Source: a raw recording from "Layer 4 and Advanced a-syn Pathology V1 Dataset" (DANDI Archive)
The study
Alpha-synuclein preformed fibrils, which seed Lewy-like aggregates, were injected into mouse primary visual cortex (V1), and neuronal calcium was imaged there in vivo: in layer 4 at 3-6 months, and at an advanced stage of pathology in Thy1-jRGECO1a mice at 11-13 months.

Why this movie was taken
It is one of many runs, a spontaneous-activity run in live Thy1-jRGECO1a mouse 1165, 13 months after injection. The file does not say whether this mouse got fibrils or was a control. Two-photon imaging of jRGECO1a, a red calcium indicator in excitatory neurons that brightens when they fire; it does not label aggregates. Left: fluorescence, fixed contrast. Right: rise above baseline (dF/F against each pixel's 30th percentile in the clip), 0% black to +16% white; fine speckle is noise and embossed edges are tissue motion. The clip is an excerpt, 0 to 59.6 s, 150 frames, from raw frames 234-833 of 3005 taken at 10 Hz. Four raw frames are averaged per frame, then rigidly aligned and smoothed in space and time, so brief events are blurred. Bleaching is uncorrected. Spatial scale not recorded; the view may be rotated or mirrored.

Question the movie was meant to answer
What spontaneous activity, if any, do excitatory neurons in this field show, and how is it distributed over space and time?

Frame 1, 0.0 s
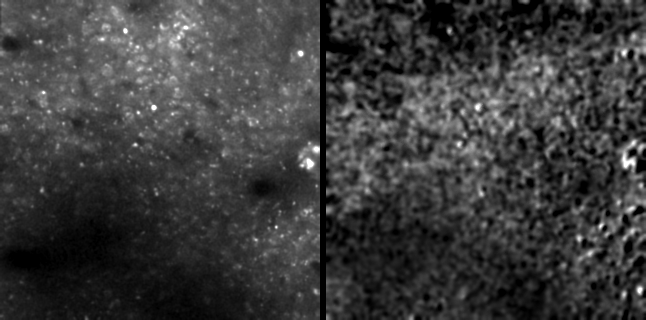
Excitatory neurons of mouse V1 lie here in a mat of dendrites and axons (the neuropil), supplied by blood vessels. When a neuron fires, calcium enters through voltage-gated channels, binds jRGECO1a and brightens it; pumps then clear the calcium, so the signal decays more slowly than the spikes that caused it. In other work, cortex without a stimulus alternates between sparse firing of single cells and shared waves of synaptic input that light the neuropil. The run asks which of these this aged field shows. Seeded alpha-synuclein can disturb synapses and excitability, but this mouse's treatment is unknown.

The tissue holds faint, ring-like cell bodies, with indicator apparently excluded from the nucleus, and many compact bright puncta. These are probably jRGECO1a trapped in lysosomes, where it is known to accumulate [PMC4846379], or lipofuscin in an old brain; they are not evidence of aggregates. Dark patches are probably vessels or their shadows.

At the start, the neuropil across the middle of the field sits about 6% above baseline, as does the poorly lit region below it, where the dF/F display damps changes. Only a few spots are brighter, suggesting weak shared activity rather than strong firing of identifiable cells. Slow drift or bleaching could also raise this first frame, and the paired bright-dark edges at one margin are tissue motion. Whether the haze decays and recurs will help decide.

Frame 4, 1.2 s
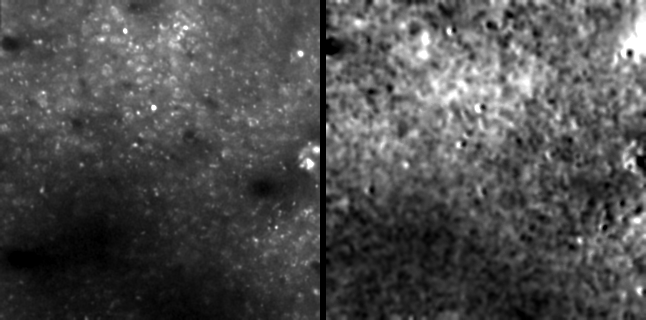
The excitatory network is moving into a shared active state, with the neuropil brightening together instead of one cell firing alone. Calcium in the haze changes little over the first 0.4 s, then climbs through 0.8 s and most clearly by 1.2 s. It is strongest in the band just below the densest group of cell bodies, and the tissue above rises too. Such a broad rise probably reflects many dendrites and axons taking up calcium during a common volley of input. Bleaching can only dim the indicator, so this increase weakens that explanation for the haze.

Within that cell group, one compact spot is emerging by 0.8 s and a close neighbour joins by 1.2 s, each 7 to 9% above its surroundings and without a dark partner. They are probably two neurons firing, or one soma and its dendrite. The poorly lit, probably vessel-shadowed region adds little, but it was already raised, so it is not silent. A strong patch at one margin also grows, but motion or focus change there could contribute, as the bright-dark pairs at the puncta show the tissue is shifting.

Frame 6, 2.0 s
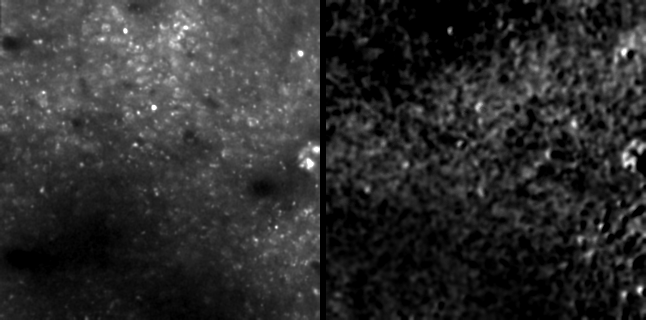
The shared active state is ending: excitatory input appears to have stopped, and neurons are clearing the calcium they took up. The neuropil dims by 1.6 s, most in the tissue above the active band, then drops steeply across the field by 2.0 s. The band keeps a weak residue, while the upper tissue falls to about baseline. The two compact spots outlast the first dimming: at 1.6 s they still stand about as far above their surroundings as at the peak, and only by 2.0 s do they mostly fade. Those cells probably fired briefly during the shared event and held their calcium slightly longer than the neuropil.

The haze loses half its height in about 0.5 s. Since jRGECO1a in Thy1 mice can lose half its signal in under 0.2 s [PMC6181368], this fits a transient volley followed by pumping and indicator unbinding, and it is far too fast for bleaching. Because baseline is only each pixel's 30th percentile, a dip toward or below it may simply mean a quiet network, not active inhibition. The persistent puncta change brightness little during the fall, so a focus shift probably adds little to it. The marginal patch shrinks but remains ambiguous.

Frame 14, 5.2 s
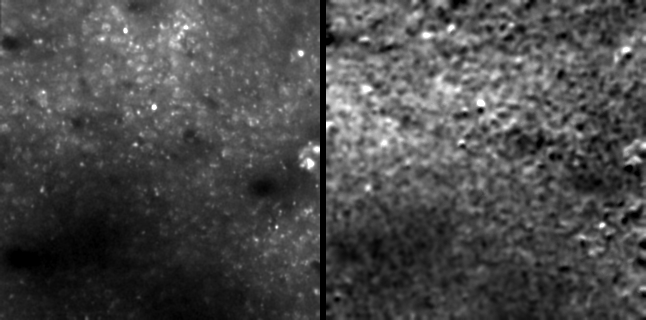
The excitatory network falls quiet and then enters a second shared active state, about four seconds after the first. Calcium in the neuropil is lowest around 2.4 s, recovers gradually through 4.0 s, sags slightly in the upper tissue by 4.8 s, then jumps by 5.2 s. This uneven climb probably reflects weak input followed by a stronger common volley. The haze does recur, which further argues against bleaching as its cause.

The new rise is strongest in the neuropil at the side of the field away from the bright marginal patch. It now includes much of the upper tissue, while the side near the patch gains least, so different parts of the network may be recruited each time. The poorly lit region looks dark in the display, where dim tissue is damped, but its fluorescence has in fact climbed by several percent since 2.4 s.

The upper of the two cells that fired in the first volley is probably active again: its spot stands about 6% above its surroundings at 4.0 s and 7% at 5.2 s. The sharpest other spots coincide with persistent puncta, and several gain dark partners at 5.2 s. The puncta also dim by several percent then, so tissue motion or slight defocus could distort the final jump.

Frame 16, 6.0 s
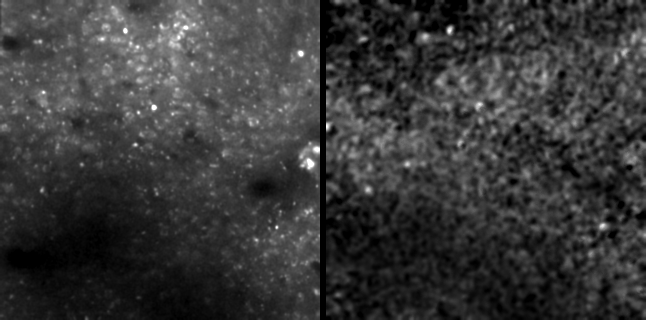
The second shared active state peaks and then collapses, as the excitatory network probably loses its common input and clears calcium. The neuropil strengthens slightly to a peak at 5.6 s, then dims steeply across the field by 6.0 s. The upper tissue again falls furthest, while weak activity lingers below the cell group and in the neighbouring band, as it did after the first event.

The haze persists at 5.6 s while many motion edges soften, so displacement alone is less likely to explain it. The drop of more than half within 0.4 s is not too quick for calcium: in other Thy1-jRGECO1a mice the indicator loses half its signal in 0.11 to 0.18 s after firing stops [PMC6181368]. The puncta had dimmed slightly at the peak and recover as the haze falls, so some focus change accompanies the event without accounting for its direction.

Two compact spots, in and just below the cell group, sharpen at 5.6 s without clear dark partners, then weaken. The upper one reaches about 12% above its surroundings and is the cell that brightened in the first volley, so one neuron is probably being recruited repeatedly. The lower one is weaker, near 7%, and probably a second neuron.

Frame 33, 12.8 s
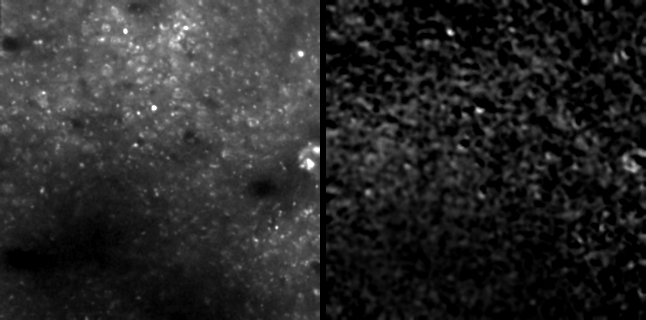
The excitatory network falls quiet, passes through one small rise, and then enters a third strong shared state before going quiet again. Neuropil calcium is low at 6.8 s, lifts modestly at 7.6 s, mainly in the upper tissue and the band away from the marginal patch, and sinks by 9.2 s. It then climbs quickly to a peak at 10.0 s, has largely collapsed by 10.8 s, and is lowest at 12.8 s. The strong volley spans the lower part of the dense cell group, the neuropil beneath it and the poorly lit region. The band away from the marginal patch keeps a residue at 11.6 s. Strong peaks four to five seconds apart suggest recurring population input, but three events do not establish a rhythm.

The cell that fired in both earlier volleys brightens at 7.6 s, about 11% above its surroundings, and again at 8.8 and 10.0 s. It therefore joins weak as well as strong population events. Other compact spots appear in the cell group at 10.0 s, so a few neighbours probably fire too. The spot on a persistent punctum is less convincing.

The puncta hold a nearly constant brightness from the quiet through the peak at 10.0 s, so neither refocusing nor a change in illumination explains this rise.

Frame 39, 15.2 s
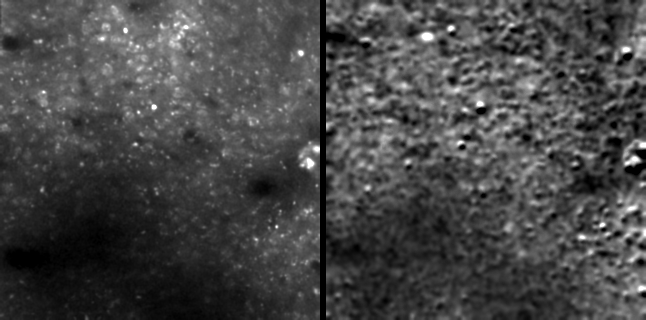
The excitatory network stays quiet for about two seconds, then enters a fourth strong shared state that reaches almost the whole field. Neuropil calcium rises only slightly around 13.6 s, sinks again at 14.4 s, then climbs through 14.8 s and is strong by 15.2 s across the dense cell group and the tissue around it. The poorly lit region looks least affected because the display damps dim tissue, but its fractional rise is among the largest, about 7%.

One compact spot in the cell group appears at 14.8 s and brightens sharply by 15.2 s, to about 13% above its surroundings. It has no dark partner, and it is the cell that fired in the earlier volleys, so it is probably one neuron coupled closely to the population.

Puncta gain strong bright-dark pairs from 14.8 s, so the tissue shifts as the haze rises. The puncta do not change much in brightness, which argues against refocusing, but the mouse may have moved. In other work, running raised V1 excitatory responses to gratings, while in darkness excitatory cells were largely unresponsive to it [PMC5030095], so movement need not be the cause. No behaviour is shown to separate these.

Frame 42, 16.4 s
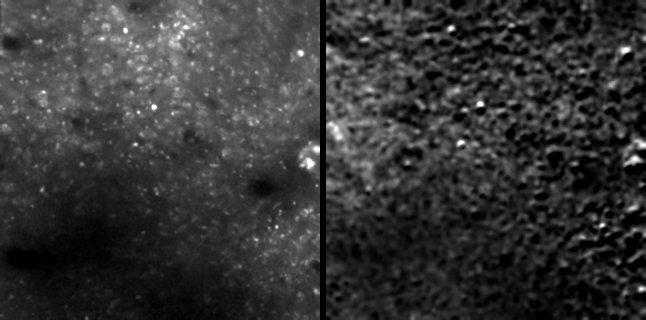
The fourth strong shared state ends as common excitatory input probably weakens and neurons clear their calcium. The neuropil dims by 15.6 s and further by 16.0 s, then levels off through 16.4 s. This decay, with a half-time of about 0.55 s, is slower than in the second volley and leaves more calcium behind, as if input tapers instead of stopping at once. The side near the bright marginal patch drops furthest, while the band on the opposite side and part of the upper tissue keep a residue. The poorly lit region, strongly raised at 15.2 s, is slow to fall and still holds some of its rise at 16.4 s.

The recurrent neuron in the dense group weakens by 15.6 s but still stands about 9% above its surroundings, and is nearly gone by 16.0 s. That loss suits jRGECO1a after a brief burst.

Bright-dark pairs at many puncta persist or strengthen as the haze falls, so sideways displacement alone did not create the haze. The puncta also keep their brightness, so refocusing probably adds little. A small patch at the edge of the residual band brightens by 16.0 s and persists, perhaps from local activity, but tissue moving into view could also explain it.

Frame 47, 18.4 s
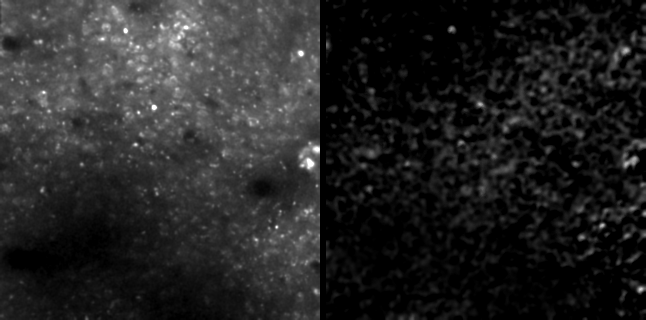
The excitatory network makes a weaker, briefer rise only about 2.4 s after the fourth strong peak, then falls quiet. Neuropil calcium stays low at 16.8 s, starts to recover at 17.2 s, peaks at 17.6 s across the upper tissue and the neuropil below the marginal patch, then dims by 18.0 s and sinks further by 18.4 s. The shorter gap argues against a fixed four-to-five-second rhythm; common input probably arrives irregularly.

Beside the dense cell group, one compact spot emerges at 17.2 s and stays bright at 17.6 s, when a neighbour within the group also brightens; each stands about 8% above its surroundings. The first is largely gone by 18.0 s, while the second lingers. The second is the neuron that joined the earlier volleys; the first is a different cell. The dark spot between them was there beforehand, so these are probably two neurons firing slightly apart in time within the volley.

Motion edges soften throughout, so sideways displacement explains neither the rise nor the final low, and the puncta keep nearly the same brightness, which makes refocusing unlikely. The patch beside the residual band fades by 17.2 s, leaving its origin unresolved.

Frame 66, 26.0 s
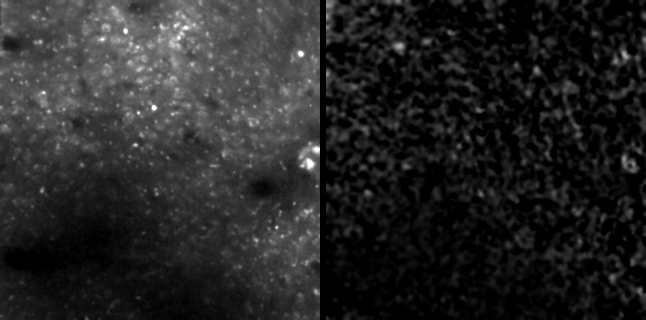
The excitatory network makes several small rises with different centres instead of one broad volley, then goes quiet again. Neuropil calcium lifts weakly around 19.2 s. It rises at 21.6 s in the upper tissue and the band away from the marginal patch, then at 23.6 s in the tissue below the marginal patch and the poorly lit region. At 25.2 s it rises across the upper tissue again and more broadly. Each adds only about 2%, and by 26.0 s the field is near baseline. Input probably arrives in separate, local bouts, although a small change in background light can mimic a fractional rise where fluorescence is low, as at 23.6 s.

Two neurons divide these events. The recurrent cell in the dense group fires with the 21.6 s rise, about 8% above its surroundings, and stays silent at 23.6 and 25.2 s. The cell beside the group, last active at 17.6 s, brightens by 24.8 s, peaks near 12% at 25.2 to 25.6 s and fades by 26.0 s. It has no dark partner and does not follow tissue shift. It fires during a weak shared rise, not in a silent network, and its remaining brightness at 26.0 s is probably calcium still clearing.

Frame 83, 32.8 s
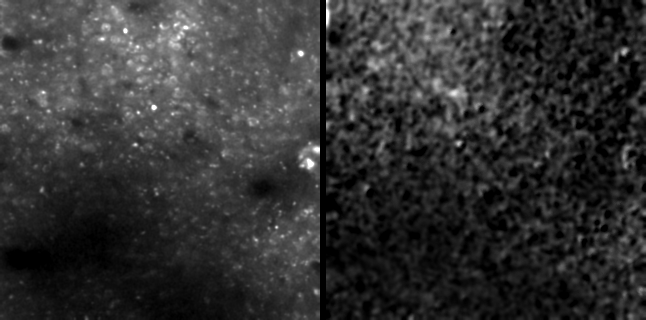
The excitatory network stays mostly quiet for several seconds, with one small local rise, and then starts a fifth strong shared state. Neuropil calcium is lowest at 26.4 to 26.8 s, rises slightly through 28.4 s, and falls again by 29.2 s. It lifts briefly at 30.8 to 31.2 s, most in the tissue below the marginal patch, drops by 32.0 s, and is strongly raised by 32.8 s. This volley centres on the dense cell group and the tissue on the side away from the marginal patch; the upper tissue on the marginal side barely joins, so recruitment again differs between events. Puncta brightness changes little as it begins.

The neuron beside the cell group almost loses its signal by 26.4 to 26.8 s, then brightens a second time to about 9% at 27.6 s and is gone by 28.4 s. It therefore fired in separate bursts, each alongside a slight neuropil rise. At 32.4 to 32.8 s a compact spot at the group's lower edge is probably another neuron firing as the volley starts.

Puncta dim by about 6% around 28 s, and the tissue shifts strongly at 29.6 and 30.4 s, both without broad haze. Neither slight defocus nor sideways motion alone produces these shared states.

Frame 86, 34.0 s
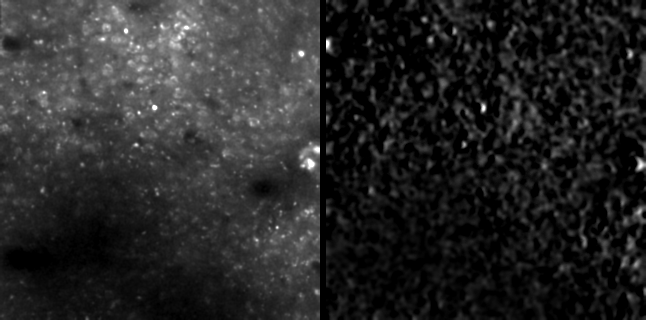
The fifth strong shared state recruits most of the excitatory network, then collapses, probably as common input stops and calcium is cleared. Neuropil calcium climbs further by 33.2 s in the tissue above and beside the dense cell group and rises strongly below the marginal patch and in the poorly lit region. Even the upper tissue on the marginal side now joins modestly, so its earlier silence was partly a delay. The signal eases at 33.6 s, then falls almost everywhere by 34.0 s, leaving a faint residue between the cell group and the marginal patch.

The spot at the group's lower edge is largely gone by 33.2 s, when a neighbour brightens without a dark partner to about 8% above its surroundings, then fades through 33.6 s. The neighbour lies where a weaker spot accompanied the second volley. The separation exceeds the tissue shift, so these are probably two neurons firing in succession.

The sharp spot at 34.0 s is a displaced punctum, not a neuron. That displacement persists through the collapse, so it did not create the haze. The haze halves in about 0.5 s, within the indicator's speed, and puncta brightness hardly changes between 33.6 and 34.0 s, so clearance alone can explain the fall.

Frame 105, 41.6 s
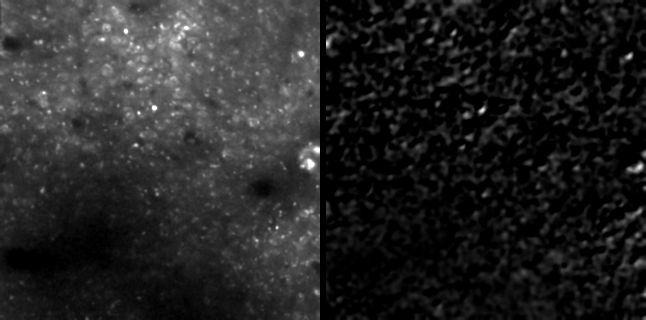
The excitatory network makes a weak rise about two seconds after the fifth strong peak, then falls quiet except for one more small rise. At 35.2 s neuropil calcium is modestly raised across much of the field, most on the side away from the marginal patch. By 36.4 s it persists mainly in the upper tissue on that side, reaching the near edge of the dense cell group, while most other tissue has returned to or below baseline. Input probably continues locally as the rest of the network quiets, although a tilt in focus could produce similar unevenness.

The neuron beside the cell group fires more strongly than before. It brightens from 34.8 s, peaks at 35.6 s about 17% above its surroundings, and still holds some signal at 36.4 s. Its peak comes after the field has begun to dim, so it probably keeps spiking as the shared input fades.

From 36.8 s the network is silent until a small rise of about 2% at 39.6 s, strongest on the side away from the marginal patch. That neuron brightens only faintly then. The rise is over by 40.4 s, and recovery is slight by 41.6 s. The persistent sharp spot is the displaced punctum, so it is not sustained firing.

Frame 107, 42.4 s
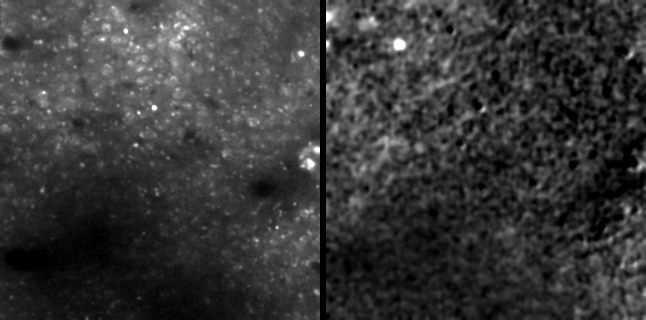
The excitatory network leaves its quiet spell and enters a sixth strong shared state, while one neuron beside the dense cell group fires strongly. Neuropil calcium rises by 42.0 s and further by 42.4 s, most on the side away from the marginal patch and least near that patch. The neuron is the sharpest event: weak or absent at 41.6 s, compact at 42.0 s, then larger and more intense at 42.4 s, about 24% above its surroundings, with no dark partner. It is the cell that fired at 35.6 s and earlier. A rise over 0.4 to 0.8 s suggests continued spiking, as calcium builds faster than pumps clear it.

Below it, a faint branched process emerges from the haze by 42.4 s, where a compact spot had brightened in the third strong volley. It may be a dendrite taking up calcium, with a weak round spot nearby that could be a soma, though a vessel wall moving into focus could look similar.

The displaced punctum fades and others turn dark as the haze rises, and puncta dim by about 2%, so slight refocusing may contribute to the haze, but hardly to the isolated neuron.

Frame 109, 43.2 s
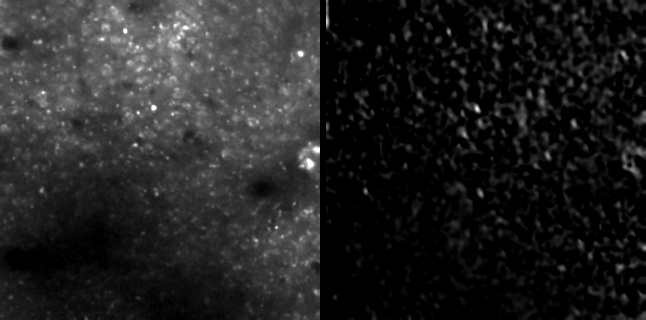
The sixth strong shared state ends within 0.8 s, as common excitatory input probably stops and neurons clear their calcium. Neuropil signal drops across most of the field by 42.8 s and is at or below baseline almost everywhere by 43.2 s. It falls furthest on the side away from the marginal patch, where the rise had been strongest, while a faint residue remains in the tissue nearer that patch. That reversal could mean the most active tissue goes most silent, but a tilt in focus would produce it too.

The strongly firing neuron is smaller but still bright at 42.8 s, then gone by 43.2 s. It loses about half its excess in the first 0.4 s and the rest in the next, close to the time course of the neuropil around it. In other Thy1-jRGECO1a mice, half the signal is lost in under 0.2 s once firing stops [PMC6181368], so calcium clearance alone can explain its disappearance, and the neuron and its surroundings probably stopped together.

The branched process is barely visible at 42.8 s and then lost, which fits brief dendritic calcium or refocusing equally well.

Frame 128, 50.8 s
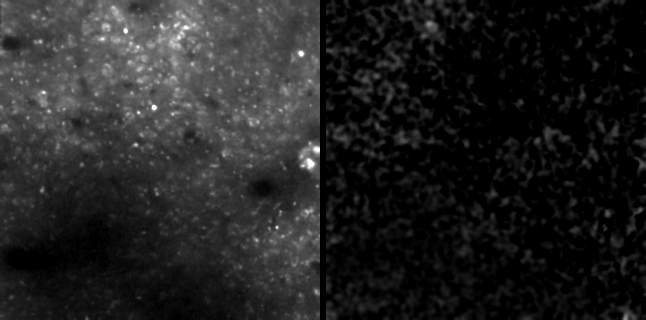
The excitatory network makes no strong volley for more than seven seconds, but small rises continue. Neuropil calcium lifts around 46.0 s in the tissue below the marginal patch, then more widely at 47.2 s, by about 2 to 3% above the lows either side. It falls by 48.4 s and rises faintly at 49.6 s, mainly below the marginal patch and in the poorly lit region, before fading by 50.8 s. These are similar in size to the weak rises between strong volleys. The hazes at 46.0 and 49.6 s are smooth, without bright-dark edges, so local synaptic input is plausible.

The 47.2 s rise is less certain. The tissue near the marginal patch shifts strongly while the rest moves little, so the brain is deforming locally, perhaps as the mouse moves, and puncta dim by several percent. Haze in still tissue far from the patch suggests some shared input, but motion or defocus may distort its size.

At 50.8 s a round, modest spot appears at the top of the dense cell group, about 5% above its surroundings and over a ring-like cell body rather than the nearby punctum. It is probably a neuron firing weakly while most neuropil is quiet.

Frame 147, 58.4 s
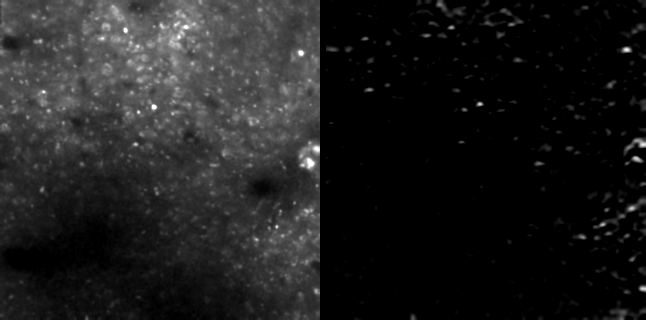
The excitatory network makes no strong volley here, but two small, local rises interrupt the quiet. Neuropil calcium is low at 52.0 to 52.8 s. It lifts at 53.6 s in the upper tissue on the side away from the marginal patch, where the rise is about 4%, while the rest of the field hardly joins. At 56.0 s it lifts along that side and in the poorly lit region, then fades, and it is lowest at 58.4 s. Weak, scattered input is probable, although refocusing could contribute where fluorescence is dim.

The neuron beside the dense cell group fires again at 53.6 s, about 7% above its surroundings and in step with the local rise. The cell at the top of the group has largely faded by 52.0 s, consistent with a brief, weak burst. The sharp spot at 56.0 and 57.2 s is a displaced punctum.

Much of the field now lies below the clip-wide baseline, and the supposedly static puncta are also dimmer than at the start, so bleaching or slow focus drift, not only a quieter network, makes late activity look weaker. By 58.4 s many puncta shift together without haze, which again shows that sideways motion alone does not create the shared states.

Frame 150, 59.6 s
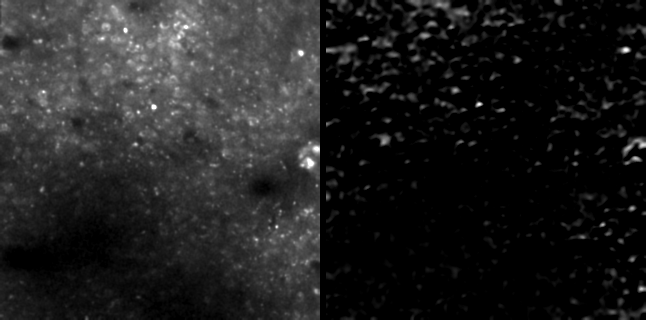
The excitatory network ends the clip by leaving its quiet low for a weak, partial shared rise, probably a small volley of input. Neuropil calcium lifts slightly by 58.8 s, more clearly by 59.2 s, and eases a little by 59.6 s. The rise is strongest in the upper tissue on the side away from the marginal patch, about 4%, reaching the dense cell group. Across the field it is only about 2%. The poorly lit region gains a few percent too, though much of the field starts below baseline and so still looks dark. It stays well below the strong volleys. Displaced puncta remain shifted throughout and break the haze into fragments, so a small focus change remains possible.

Below the cell group on that same side, one compact spot is faint at 58.8 s, peaks at 59.2 s about 12% above its surroundings, and fades partly by 59.6 s. It was absent at 58.4 s under nearly the same tissue shift, and it stays dark in earlier frames with a similar displacement, so motion does not explain it. It is probably a neuron, or a dendrite of one, firing with the volley. It lies where the branched process appeared at 42.4 s and a spot brightened at 10.0 s.

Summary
Excitatory neurons of V1 share synaptic input through dense neuropil. Spikes admit calcium, which brightens jRGECO1a until pumps clear it. In this clip the neuropil alternated between quiet and broad, low-amplitude rises, probably volleys of common input. Six strong ones, about 4 to 7% of baseline, peaked at 1.2, 5.6, 10.0, 15.2, 33.2 and 42.4 s. Weaker or more local rises filled much of the time between and after them, for example at 7.6, 17.6, 21.6, 23.6, 25.2, 31.2, 35.2, 39.6, 47.2, 53.6 and 59.2 s. Strong peaks were 4 to 18 s apart, their centres differed, and each lost half its height in about 0.4 to 0.6 s. That is well within the speed of jRGECO1a in Thy1 mice, which can lose half its signal in 0.11 to 0.18 s [PMC6181368].

Two probable neurons recurred. One in the dense cell group brightened with each of the first four strong volleys and with weaker rises at 7.6, 17.6 and 21.6 s. Another beside the group fired at 17.6, 25.2-25.6, 27.6, 35.6, 42.4 (its largest, about 24%) and 53.6 s. Strong sideways motion without haze (29.6-30.4 and 58.4 s) shows that displacement alone does not create the shared states.

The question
The movie answers it in part. It shows spontaneous activity in two probable forms: recurring, irregular neuropil rises that differ in location, and sparse firing of a few cells, mostly alongside those rises. The best population evidence is the rise and fall at 9.2-10.8 and 14.4-16.4 s, when persistent puncta kept nearly constant brightness, so neither refocusing nor a change in illumination explains the haze. In a grating run from the same mouse, neuropil likewise rises about every four seconds with puncta steady, which supports reading such haze as calcium. The best cellular evidence is 14.8-15.6, 34.8-36.4 and 42.0-42.8 s. Most visible cell bodies showed no convincing transient, though averaging could hide brief ones.

Puncta dim slightly at 5.2, 33.2 and 42.4 s, so motion or focus may distort those events. The dF/F display damps dim tissue: the poorly lit region looks quiet but takes part in most volleys. Both haze baseline and puncta decline through the clip, so bleaching or focus drift exaggerates the late quiet. No strong volley followed 43.2 s, but an equally long gap separates the peaks at 15.2 and 33.2 s. With treatment unknown, nothing here can be attributed to alpha-synuclein.

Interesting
1. The two recurrent neurons behave differently. The cell in the group follows the field closely until 21.6 s and then stays nearly silent, even in the strong volleys at 33.2 and 42.4 s. The cell beside it is silent in most early strong volleys and fires mainly later, once (35.6 s) as the field was already fading. They may belong to different ensembles, or slow focus drift may have favoured one over the other. I am fairly confident that each is one firing cell, but not of the cause. Tracking both at the full 10 Hz over all 3005 frames, with neuropil subtraction, would test this.

2. A branched structure at 42.4 s converges where a compact spot brightens at 10.0 and 59.2 s. One neuron or dendrite may have been active three times. The 59.2 s event is not explained by tissue shift, but a vessel wall could still produce the branches. Confidence is low to moderate. A z-stack and faster imaging of that site would help.

3. Strong volleys came in a run of four up to 15.2 s and then became sparse, and some accompanied tissue shifts. Arousal or movement may gate them, or the grouping may be chance with only six events. Confidence is low. Running speed, pupil size and a calcium-insensitive reference fluorophore recorded together would help decide.

